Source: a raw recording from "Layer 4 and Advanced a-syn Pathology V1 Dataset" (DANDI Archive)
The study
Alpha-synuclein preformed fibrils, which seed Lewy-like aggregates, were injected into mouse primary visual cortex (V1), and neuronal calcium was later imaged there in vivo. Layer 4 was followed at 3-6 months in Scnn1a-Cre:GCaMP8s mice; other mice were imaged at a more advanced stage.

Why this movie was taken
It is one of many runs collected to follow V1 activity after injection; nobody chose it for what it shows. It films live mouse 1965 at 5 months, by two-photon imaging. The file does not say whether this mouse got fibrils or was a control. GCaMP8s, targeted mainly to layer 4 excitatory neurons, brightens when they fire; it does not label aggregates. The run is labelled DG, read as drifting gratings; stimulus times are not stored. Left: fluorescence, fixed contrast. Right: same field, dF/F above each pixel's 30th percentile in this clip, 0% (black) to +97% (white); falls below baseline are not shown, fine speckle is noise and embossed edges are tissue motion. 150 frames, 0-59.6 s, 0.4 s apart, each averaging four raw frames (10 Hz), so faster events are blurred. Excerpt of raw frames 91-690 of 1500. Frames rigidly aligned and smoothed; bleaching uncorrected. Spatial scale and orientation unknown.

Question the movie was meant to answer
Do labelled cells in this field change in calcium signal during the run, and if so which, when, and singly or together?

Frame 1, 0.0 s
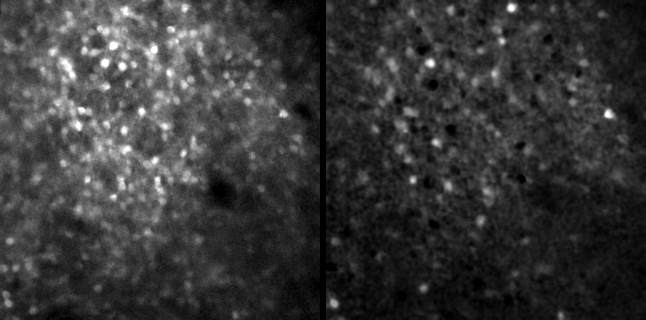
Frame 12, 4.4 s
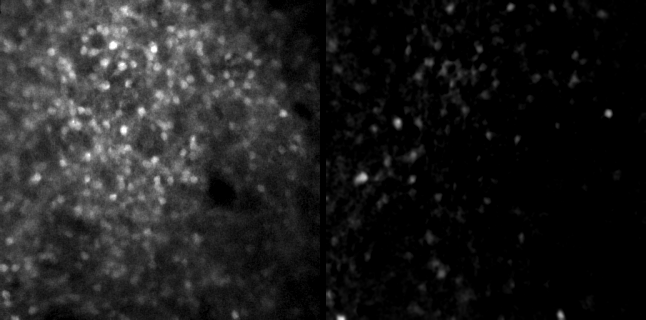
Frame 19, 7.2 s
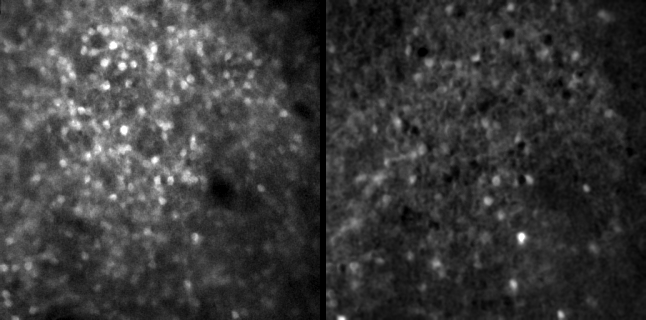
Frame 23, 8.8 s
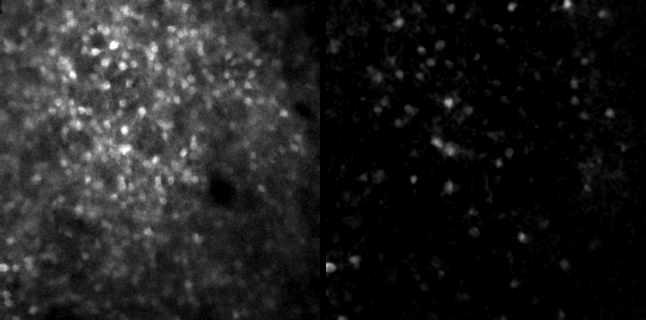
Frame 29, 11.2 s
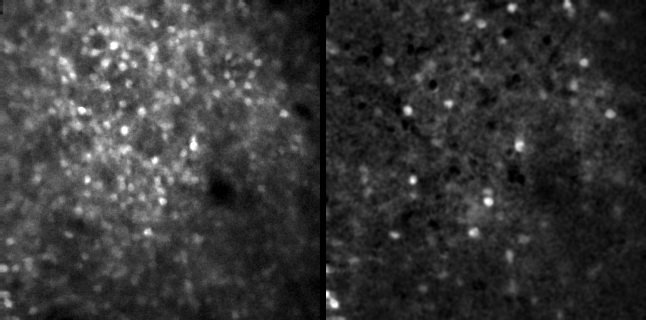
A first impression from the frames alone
The set of active cells turns over on a scale of 10-30 s, much slower than the 4 s rhythm. Seen: one cluster soma is visible from 0.0 to 15.2 s, another from 8.0 to 16.8 s, and one of the touching pair is intermittently raised from 1.6 to 16.0 s. These are mostly lost after about 16 s. Other somata hold plateaus at about 26-42, 36-46 and 31-60 s. Membership therefore seems to have a slow component that one-cycle descriptions miss. Inference: slow gain or arousal changes, adaptation, or drift in which cells take part. The turnover near 16 s coincides with embossing, so a lasting focus change is a serious rival.

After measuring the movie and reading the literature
Active cells change over seconds, as elsewhere
In this mouse visual cortex recording individual neurons stay bright for about 4 to 12 seconds at staggered times, so the active group gradually changes, and five other movies, including one of spontaneous activity, show similar persistence.

What goes against the first reading comes first. Only 13 of 124 clearly changing cells stay raised for 16 s or more; 111 have longest episodes of 4-12 s. There is no single break at 16 s: change peaks near 17 s and 26 s, and most exits fall at 24 s. Random time shifts of each cell reproduce the fall in population similarity, so coordinated switching is not needed. The tests that would name a cause, stimulus times and behaviour, cannot be run.

What remains is real. Similarity between 4 s cycles falls from 0.68 to about zero by four or five cycles. After removing global brightness and motion it is 0.29 at 4 s and 0.10 at 8 s, above cycle shuffling (limit 0.06). Runs of two or more cycles occur in 89 of 124 cells against 41.6 expected. All five other movies show excess similarity at 4 s, but only two of them at 8 s; one of those is a spontaneous run. So gratings are not required for this persistence, but the comparison covers few mice.

Could processing produce it? The 30th-percentile display baseline was avoided by using the fluorescence panel. The 4-frame averaging (0.4 s) and smoothing are too short to make 4-12 s episodes. Clipping flattens some plateaus, yet 274 never-clipped ROIs give nearly the same result (0.26). The 60 s excerpt limits long lags: mean subtraction pushes them negative, and episodes are cut at its ends. Episode counts come from cells selected for slow change.

Focus drift is not fully excluded. The image drifts slowly, and a common trend with step explains 30% of variance against 25-28% for shifted cells. Removing it abolishes most similarity, but does so for shifted cells too. Against drift, trough differences are compact, two-signed, soma-sized spots in flat surroundings, and many cells rise and return. The texture check is insensitive to mild blur.

Two of five other movies return to earlier patterns at 24 and 44 s, hinting at repeated stimuli there; the main movie has no such return.

The most economical account is ordinary seconds-long activity of single cells with staggered timing and at most weak shared timing. GCaMP8s is much faster than these episodes, so sustained firing or slow clearance is inferred, not shown. The nearest paper opened, PMC6458908, reports slow, mixed-sign, arousal-linked rate changes in cortical neurons. What is left here is a short description in layer 4 of one mouse whose injection is unknown; nothing links it to synuclein.

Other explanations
Stimulus identity or order (about 35% that it contributes, 15-20% as main cause here). For: recurrence at 24.0 s (r=0.21) in rec_16239365, same mouse at 3 months, and 44.0 s (r=0.26) in rec_16239135, both beyond a 99% circular-shift null with motion removed. Against: no comparable return in the main movie (only r=-0.08 at 32 s, at the null limit); the spontaneous run also turns over. Decisive test, stimulus times, cannot be run.
Slow focus or depth change (about 15% as main cause; may contribute). For: image correlation with the early mean drifts from about 0.97 to 0.91-0.93; PC1 is step-like at 22-37 s; a common linear, quadratic and step trend slightly exceeds its null, and removing it takes the 4 s similarity from 0.29 to 0.03-0.06. But random-timed slow cells fall equally far after the same removal (null 0.04-0.07), so that test does not discriminate. Against: early-late trough differences are compact soma-sized spots of both signs with flat surroundings; background texture across 16 s equals a control gap (0.0286 both); many cells rise and return. The texture statistic barely responds to a 1 px blur (0.0297), so mild defocus is not excluded. The inactive-cell spread rose from 0.080 to 0.093.
Coordinated epochs from arousal (about 25% as contributor): the small shared-timing excess above.
In-plane motion (about 5%): under 1 px, regressed out. Bleaching (under 5%): changes go both ways.

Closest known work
Nearest: PMC6458908 (passages opened). Single cortical neurons, mainly mouse prefrontal spiking, change rate over tens of seconds and minutes, with positive and negative coupling to the population, largely set by arousal; it cites mixed-sign arousal coupling in V1. Same: slow, mixed-sign single-cell change. Differs: spikes, other area, longer scale, arousal measured. Left as new here: only the description in layer 4 GCaMP8s V1 cells of a fibril-study mouse, at a shorter scale, with no cause.
PMC9481246 (passages opened): behaviour shifts baseline activity and lowers similarity between stimulus blocks in mouse visual cortex; minutes, behaviour measured.
PMC8376248 (passages opened): in V1 layer 2/3, 42% (spontaneous) and 37% (evoked) of active cells are common to sessions 5 min apart.
PMC8397766 (passages opened): grating responses stable across sessions, movie responses drift over weeks.
PMC10060165 (passages opened): indicator kinetics.
PMC8643497 (passages opened): striatal fibril seeding leaves transient kinetics unaltered, amplitude raised.

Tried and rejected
A reading of coordinated switching between epochs was dropped: randomly shifted cells reproduce the decay. Trend-and-step removal was tried as a focus test and found uninformative, because shifted cells behave alike. Window tests: with motion regressed inside short windows, 4 s similarity is 0.05 (0-24 s; shuffle limit 0.03) and 0.09 (30-60 s; limit 0.07), and below zero at 8 s; with regression over the whole clip it is 0.21 in 30-60 s (null 0.16-0.22). So persistence within windows is short. rec_16239373 failed as a depth control because fields did not align (peak correlation 0.08). The 4 s rhythm is weak or absent in the other movies' global power, so their trough split is nominal. The first registration script failed.

